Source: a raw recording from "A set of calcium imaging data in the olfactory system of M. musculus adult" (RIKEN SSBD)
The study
In vivo two-photon GCaMP imaging of the adult mouse olfactory system, from sensory neurons to mitral/tufted cells, comparing activity during nasal airflow (natural breathing, artificial sniffing or continuous flow) and during odors at several dilutions.

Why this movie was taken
It is one of many trials, here with continuous nasal airflow in place of sniff pulses (a matching series uses one artificial sniff per 0.6 s) and odor 'Hex' (hexanoic acid or hexanal) at 1:100. These conditions are read from file labels. The target is olfactory bulb mitral/tufted cells, inferred to be dendrites in glomeruli; the GCaMP variant is not recorded. Both panels show the same 509 x 24 µm strip. Top (gray): fluorescence, lightly smoothed. Bottom: dF/F against the mean of 47-52 s, 4 µm blur: black no change, red +30%, yellow +80%, white +150% or more, blue -25%, cyan -50%. 207 frames, 0.106 s apart, each the mean of 3 scans, cover 47.0-68.8 s of a 76 s recording. Odor times are not recorded; onset near 54 s is inferred from sampled trials of the series, and the odor may be pulsed. No motion or bleaching correction.

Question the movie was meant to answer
Does the signal along the strip change around odor delivery under continuous airflow, and if so where, when and in which direction?

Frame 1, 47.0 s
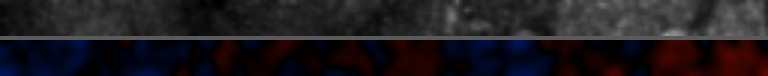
Mitral and tufted cells, the output neurons of the olfactory bulb, are probably being sampled here through their apical dendritic tufts in several neighbouring glomeruli. Sensory neurons expressing the same odorant receptor converge on a glomerulus and release glutamate onto these tufts. Depolarization then admits calcium through NMDA receptors and voltage-gated channels, and GCaMP brightens. Periglomerular, short-axon and granule cells oppose that drive, so an odor can raise calcium in some glomeruli and lower it in others. Other work shows that many sensory neurons also respond to airflow itself, and sniffing normally packages input into rhythmic bursts. Continuous flow removes that packaging, so the trial asks how the output cells respond to the hexyl odor without a sniff rhythm, and in which direction.

The neurons are now in their pre-odor state, under airflow alone. Resting GCaMP fluorescence is uneven, strongest toward one end of the strip, where the neuropil is probably denser in labelled dendrites or better in focus. Calcium differs only weakly from baseline, in mixed patches slightly above and below it; the broadest mild elevation lies in the brighter end. Spontaneous or airflow-driven activity could contribute, but photon noise or slight tissue movement could produce the same pattern, and one frame cannot separate them.

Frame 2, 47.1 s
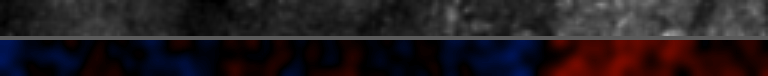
Mitral and tufted cell dendrites in the brighter end of the strip appear to raise calcium together, before any odor is expected. Within about 0.1 s, dF/F goes from near baseline to about +10% across roughly 90 µm of neuropil, and the raw fluorescence there brightens slightly. The rise stops sharply where the bright neuropil ends, and the tissue just beyond stays slightly below baseline. The far tip, already elevated, does not rise with it.

That extent and edge would suit one glomerulus, or two adjoining ones. Sister cells in a glomerulus share sensory input and, from other work, are coupled by gap junctions [PMC12637039] and glutamate spillover, so a spontaneous or airflow-driven burst could recruit their tufts together. In sister trials with sniff pulses, this same stretch swings with every sniff between the same borders, so it is probably an airflow-sensitive unit. The coherent patch makes photon noise alone unlikely, and a focus shift is now the weaker alternative. One step cannot show whether the rise lasts or recurs.

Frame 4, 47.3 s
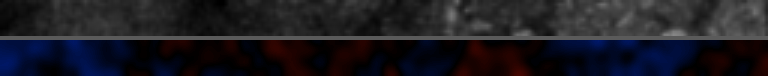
The brighter-end dendrites do not hold their raised calcium. Within about 0.2 s the signal across that neuropil becomes patchy, then falls slightly below baseline over most of the stretch, and the raw fluorescence dims with it. The far tip peaks about 0.1 s after the main patch, then returns close to baseline, while the tissue just beyond the bright edge goes from slightly below baseline to slightly above.

A brief burst in the mitral and tufted tufts could end this way if calcium were quickly pumped out, and the dip could simply mean that the 47-52 s average includes other such bursts. The speed is no obstacle: in sister trials with sniff pulses, this same neuropil rises and falls within each 0.6 s cycle. Bright structures keep their positions, and the compact structures just beyond the edge do not dim with the neuropil, so movement or a focus shift is less likely, though not excluded. Fluctuations of this size, about 5-10%, are the background any odor response must exceed.

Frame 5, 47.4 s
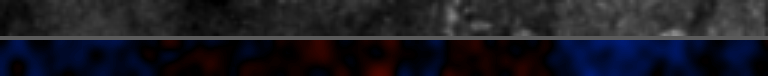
The dendrites in the brighter end stay in their low-calcium phase. Over this 0.1 s their signal remains mildly below baseline and becomes more uniform up to the same sharp edge, while the far tip now slips slightly below baseline too. The tissue just beyond the edge stays weakly above. A dip shared across the neuropil for two successive frames is hard to explain by photon noise alone, so these tufts probably fluctuate together.

The cause is still open. The tufts could be settling to a lower resting calcium between bouts of airflow-driven input, with periglomerular inhibition possibly contributing, or a slight focus shift could dim this neuropil as one unit. The opposite signs across the edge fit either reading and are too weak to show lateral inhibition. At the dim end, small patches shift without a consistent direction, as expected where few photons are collected. Nothing here resembles an odor response.

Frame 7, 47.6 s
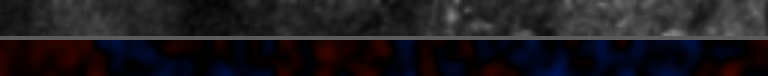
The mitral and tufted dendrites remain in their pre-odor state, and no calcium event stands out. In the brighter end, the shared dip ends within about 0.1 s as the neuropil returns to near baseline with faint patches above it. One frame later most of it is weakly below again, without the earlier uniformity. This weakens my suggestion that the tufts were settling to a lower resting calcium, since such a state should have outlasted two frames.

At the opposite, dimmer end, roughly 60 µm of tissue passes from mildly below baseline, through a mixed pattern, to mildly above. A small airflow-driven or spontaneous input to another glomerulus could do this, but the change is no larger than the flicker elsewhere. The two ends do not move together, so a uniform brightness change across the strip is unlikely; local focus shifts and photon noise remain possible.

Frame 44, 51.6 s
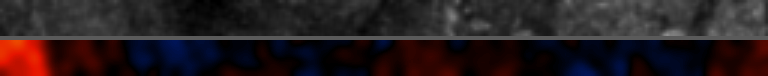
The dendrites at the extreme dim end of the strip fire what looks like a real calcium transient, the largest so far. They sit slightly below baseline until 51.1 s, rise at 51.3 s, reach about +40% on average and nearly +60% locally at 51.4-51.5 s, and are still near +30% at 51.6 s. The raw fluorescence brightens there too. This fast rise and slower fall suit a brief burst reported by GCaMP, though the low resting signal enlarges the percentage.

The signal stops sharply about 33 µm in, so one glomerulus or a single cell's tuft, cut by the field edge, is probably active. The adjoining neuropil rises only to about +15%, starting about 0.2 s earlier, and is already fading. If the inferred odor onset is right, this is spontaneous or airflow-driven activity; sister trials show similar sporadic events confined to this stretch.

Earlier, the brighter-end neuropil repeated its coherent rise at 48.7-48.8 s, to about +10% overall and +20% in a narrow patch, then dipped to about -10% at 49.5-49.8 s. Recurrence with the same borders supports a glomerular unit driven irregularly. The mild rise I noted at the dim end at 47.6 s crossed the 33 µm border, so it was probably not one glomerulus's input.

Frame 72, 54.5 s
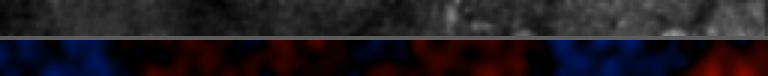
The dim-end dendrites ended their burst quickly: calcium falls to about +15% by 51.7 s and is back at baseline by 51.9 s, so the event lasted only about half a second. Calcium clearance and GCaMP unbinding could explain the return. Brief rises to about +10% near 52.9 and 53.9 s are separate small events, and the slight undershoot between them need not mean inhibition.

The rest of the strip keeps its weak, local fluctuations under steady airflow. The zone with compact structures reaches about +12% at 52.8-52.9 s, and the dim neuropil between it and the dim end about +8% from 53.0 to 53.5 s. The far-tip dendrites reach nearly +20% at 53.9-54.0 s, return to baseline by 54.2 s and sit barely above it at 54.5 s. The neuropil across the dark gap does not follow, staying near or slightly below baseline, so the tip may be a separate glomerulus receiving intermittent input. Although odor onset is inferred near 54 s, no sustained response is visible yet.

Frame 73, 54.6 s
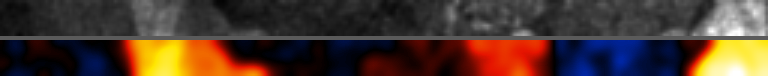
Mitral and tufted dendrites in at least three separate zones now raise calcium together, the first change that looks like an odor response. Within about 0.1 s the far tip goes from barely above baseline to above +100%. A stretch about 85-175 µm from the dim end leaves baseline for about +80% in its core and up to +50% on its flank, and a third, about 50 µm wide, reaches roughly +30%. Raw fluorescence brightens clearly in the first two.

Probably hexyl-odor-sensitive sensory neurons have released glutamate onto selected glomeruli, whose borders would explain the sharp edges; the core and flank may be two glomeruli or one unevenly labelled one. The size, selectivity and shared timing argue against a focus shift, and support the far tip being a separate glomerulus. All three zones also rise first in the sister trials of this odor.

The neuropil beside the tip dips slightly further, to about -10%, but it was already below baseline, so this is not yet odor inhibition. The dendrites that burst at 51.6 s stay near baseline, so that burst does not predict odor tuning.

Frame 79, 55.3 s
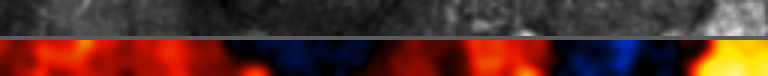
The odor response spreads through the glomerular dendrites in sequence, then begins to repeat. The far tip peaks near +150% or above at 54.7-54.8 s, and the hot core near the dim end at 54.8 s. A previously quiet zone beside the third one climbs to about +50% by 54.8-54.9 s, as the third fades. The whole dim-end stretch up to the core joins only at 55.1-55.2 s, reaching roughly +20-30%, so it does respond, contrary to my last note.

At 55.3 s the far tip and third zone rebound together, about 0.65 s after their first rise. A pulsed odor is the likeliest pacemaker: sister trials with sniff pulses show the brighter-end neuropil swinging with each air pulse even before odor, and that swing is missing here, so the airflow itself seems steady. Glomerular sensitivity and periglomerular inhibition probably set the different delays. The tip's drop to about +45% within 0.4 s shows how quickly this calcium signal can fall.

The neuropil beside the tip remains below baseline, by about 5-10% overall and 15% in a narrow patch. Lateral inhibition is possible, but so is a loss of tonic excitation.

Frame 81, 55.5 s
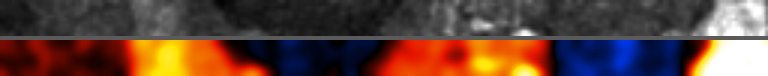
The odor-driven glomerular units fire a second cycle, in much the same order as the first. The far-tip dendrites climb back to about +150% by 55.4 s and hold there, and the third zone reaches about +60%, with small compact structures, perhaps cell bodies or thick dendrites, going higher. The core near the dim end follows at 55.5 s, jumping from about +30% to +75-85% with its flank near +40-50%, while the zone beside the third climbs to about +30-40%. Such repeatable lags probably reflect how quickly each glomerulus's sensory input and local inhibition act on a shared rhythm, most likely odor pulses. Other work shows that mitral and tufted cells can follow fluctuating odor at this rate and well above it [PMC9145232].

The dim-end dendrites instead fall from about +30% to +10%. Opposite changes across the sharp border with the core argue for separate glomeruli and against a focus shift.

Beside the tip, suppression broadens slightly as the tip fires, which fits lateral inhibition, but its deepest patch only reaches about -20%, with no clear step timed to the tip.

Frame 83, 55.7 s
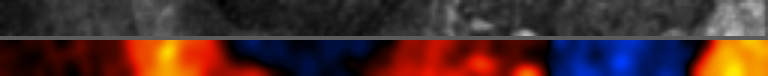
The responding mitral and tufted dendrites now leave the second cycle in the order they entered it. Far-tip calcium falls from above +150% to about +70% in 0.2 s, and the third zone drops from roughly +50% to near +10%. The core near the dim end peaks one frame later, near +90% at 55.6 s, before slipping to about +65%; the zone beside the third holds, then declines to about +25%. This preserved lag suggests that each glomerulus follows the shared rhythm at its own delay, as input wanes, calcium is cleared and periglomerular inhibition perhaps helps end the burst.

In the third zone, compact structures stay near +35% while the surrounding neuropil nears baseline. They may simply have peaked higher, or, if thick dendrites or cell bodies, clear calcium more slowly.

Beside the tip, suppression persists and deepens slightly even as the tip falls. Delayed lateral inhibition could outlast its drive, but this weakens a tight link to tip firing.

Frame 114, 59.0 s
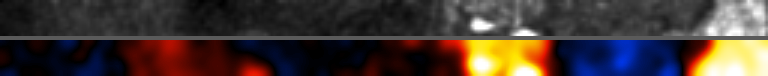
The odor response has become more selective after several more cycles. The third zone's dendrites have strengthened, peaking near +85% against about +60% before. The zone beside them has not fallen silent but has shrunk step by step, from peaks near +30% to about +12%, and the core near the dim end has fallen from +85% to about +60%. The dim-end dendrites are back near baseline, after one brief burst at their extreme end near 56.5 s. The far tip still swings between about +40% and nearly +150%, with the core about one frame behind. Adapting sensory input or growing inhibition could weaken some units while sustained input builds up another; glutamate released onto these dendrites can likewise adapt or facilitate in other work [PMC8059884].

In the third zone the neuropil still sinks to about +15% between bursts, but the compact structures now stay near +65-80%, up from +35%. Calcium therefore sums from burst to burst in what are probably cell bodies: the clearest measures about 13 by 8 µm.

Tip peaks come about 0.6 s apart. The neuropil beside the tip stays low, about -10% and nearly -20% in its narrow patch, and changes by only a few percent through the cycle, although sister trials show it swinging strongly whenever airflow is pulsed. So the rhythm probably comes from odor pulses, and the suppression fits sustained inhibition or lost tonic input better than burst-by-burst lateral inhibition.

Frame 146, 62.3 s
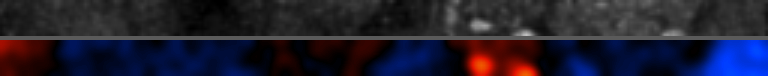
The odor response has ended, and the output neurons are in an after-state that differs between glomeruli. The last burst comes at about 60.2 s, and the far tip is back at baseline by 60.8 s. It then sinks to about -20% and stays there from 61.2 to 62.3 s, with no sign of the 0.6 s rhythm. The core and the zone beside the third also settle 5-10% below baseline. Lingering inhibition, spike afterhyperpolarization or adapted sensory neurons could explain this low state. The same after-dip follows the odor in the sister trials, so it is part of the response.

The neuropil beside the tip leaves its suppression as soon as the bursts stop, overshooting to about +10% at 61.0 s before settling slightly below baseline. That timing fits release from sustained inhibition or return of tonic input; the overshoot may be rebound or another spontaneous burst. The nearer part of the dim end makes a similar brief rise at 60.8-60.9 s.

In the third zone, one compact structure holds about +40% and the other about +25% above nearly recovered neuropil, so calcium lingers in these probable cell bodies through slow clearance or continued firing. The extreme dim end, with much the same border as the 51.6 s burst, rises to about +10% at 62.3 s, consistent with a sporadically active, separate unit.

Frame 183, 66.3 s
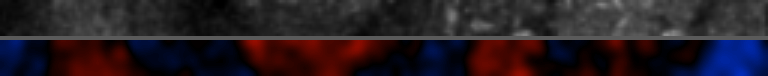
The output neurons are still settling after the odor, with calcium draining slowly from a few cells and a lasting low state at the far tip. In the third zone, the brighter compact structure falls from about +40% to near +15% by 64 s, with a time constant of about 2 s since the bursts ended, and at 66.3 s both barely exceed their neuropil at about +10%. In sister trials with sniff pulses the same structures reach similar peaks but lose their calcium sooner, so slow clearance alone does not explain the tail; continued firing after the odor probably contributes.

The far tip remains mostly between -15 and -20%, at least 4 s after its bursts stopped. That is long for spike afterhyperpolarization, so adapted input or prolonged inhibition is likelier. Its recurrence after each trial's odor makes slow focus drift a poor explanation. The tip nevertheless rises to near baseline at 66.0-66.1 s and drops again, while the neuropil beside it rises slightly too. Weak airflow-driven input may therefore persist, though shared movement is possible.

Dendrites between the core and third zone show a mild elevation, near +10%, perhaps weak rebound or returning tonic drive. The extreme dim end has lost its rise and sits slightly below baseline.

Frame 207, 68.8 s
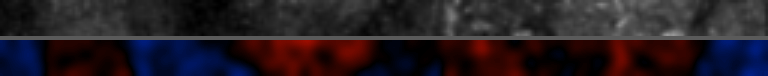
The output neurons are back to weak, glomerulus-by-glomerulus activity like that before the odor, without odor-sized bursts. Dendrites about 33-87 µm from the dim end lie slightly below baseline through 68.6 s, then rise together to a few percent above it at 68.7-68.8 s. The core stays below baseline across a sharp border, as does the extreme dim end, so this stretch is probably a separate glomerulus receiving airflow-driven or spontaneous input, though the change is no larger than ordinary flicker.

Dendrites between the core and third zone are near baseline at 68.2 s and rebuild to about +10% by 68.8 s, so the mild elevation at 66.3 s was not steady. That fits intermittent input better than a sustained rebound.

The third zone's compact structures can no longer be told from their neuropil, both within a few percent of baseline, so their odor-driven calcium has cleared. The far tip eases from about -13% to -8%, continuing a slow climb from -20% just after the odor. Sister trials recover over the same several seconds, which supports fading adaptation or inhibition rather than bleaching or focus drift.

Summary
Sensory neurons excite mitral and tufted cell tufts glomerulus by glomerulus, local interneurons probably restrain them, and GCaMP reports the resulting calcium. From 47 to 54.5 s, under airflow alone, the tufts mostly fluctuated weakly, apart from coherent rises of about +10% in the neuropil beside the tip (47.1 and 48.8 s) and a brief +40-60% burst at the dim end near 51.4 s that was over by 51.9 s. At 54.6 s the far tip, the core near the dim end and a third zone rose together, the tip soon reaching about +150%. Calcium then cycled ten times, about every 0.6 s, until about 60.2 s, the core lagging the tip by about 0.1 s throughout. The core fell from about +120% to +60% peaks, the zone beside the third from +50% to about +10%, while the third zone grew until about 57 s and held near +75-90%. Neuropil beside the tip stayed about 10% below baseline during the odor, nearly 20% in a narrow patch, and overshot briefly at 61.0 s. Compact structures in the third zone decayed with a time constant of about 2 s. The tip sank to about -20% after the odor, easing to about -8% by 68.8 s.

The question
Yes, the signal changes, and this trial shows clearly where, when and in which direction. From 54.6 to about 60.5 s, calcium rises at the far tip (outermost 48 µm or so), in the third zone (about 310-360 µm from the dim end), in the core and flank (about 85-175 µm) and, more weakly and with adaptation, in the zone at about 255-300 µm. It falls in the roughly 90 µm of neuropil between third zone and tip, which was already slightly low just before onset. Afterwards the tip, and more weakly the core and the 255-300 µm zone, lie below baseline. A second continuous-airflow trial gives the same map, directions and ten-cycle rhythm. In the two sniff-pulse trials the same zones respond, but the neuropil beside the tip also swings with every sniff before, during and after the odor, and is suppressed about twice as deeply (near -20%). So odor-excited zones need no sniff pulses, while airflow pulsing mainly drives this neighbouring unit. Odor timing is unrecorded, there is no blank trial, and only two trials of each kind were compared.

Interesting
1. The 0.6 s rhythm under continuous airflow is probably the output cells following odor pulses. The airflow-sensitive neuropil beside the tip has almost no sniff rhythm here (fluctuations of about 5% before odor, without a 0.6 s peak, against about 16% locked to the sniffs in a pulsed trial), which argues against a mislabelled trial or strong residual air pulsing. The rhythm is certain, its source likely but not recorded. Record nasal pressure and odor concentration alongside imaging, and vary the odor pulse rate.

2. The unit that reports airflow best is the one the odor suppresses, and it barely follows the odor bursts. Sustained lateral inhibition or lost tonic input could explain this. In other work, suppressed mitral/tufted calcium nearly always came with reduced glutamate input [PMC8059884], which favors lost drive. The decrease is fairly certain, the mechanism not. Image glutamate or sensory terminals together with output dendrites, and block GABA receptors locally.

3. In the third zone, compact structures sum calcium across bursts and outlast their neuropil by seconds. At about 13 by 8 µm, the clearest is probably a cell body beside or in the glomerulus, perhaps an external tufted cell. Their calcium lingers longer in both continuous-airflow trials than in both sniff-pulse trials (at 61.5-63 s, about +40-50% against +25% in the brighter one), despite similar peaks. Fixed slow clearance would not predict that, so prolonged firing, cut short by sniff-timed inhibition, is a good guess. Display clipping near +150% hides any difference at the peaks. Recording spikes from these cells while switching airflow pattern would test it.

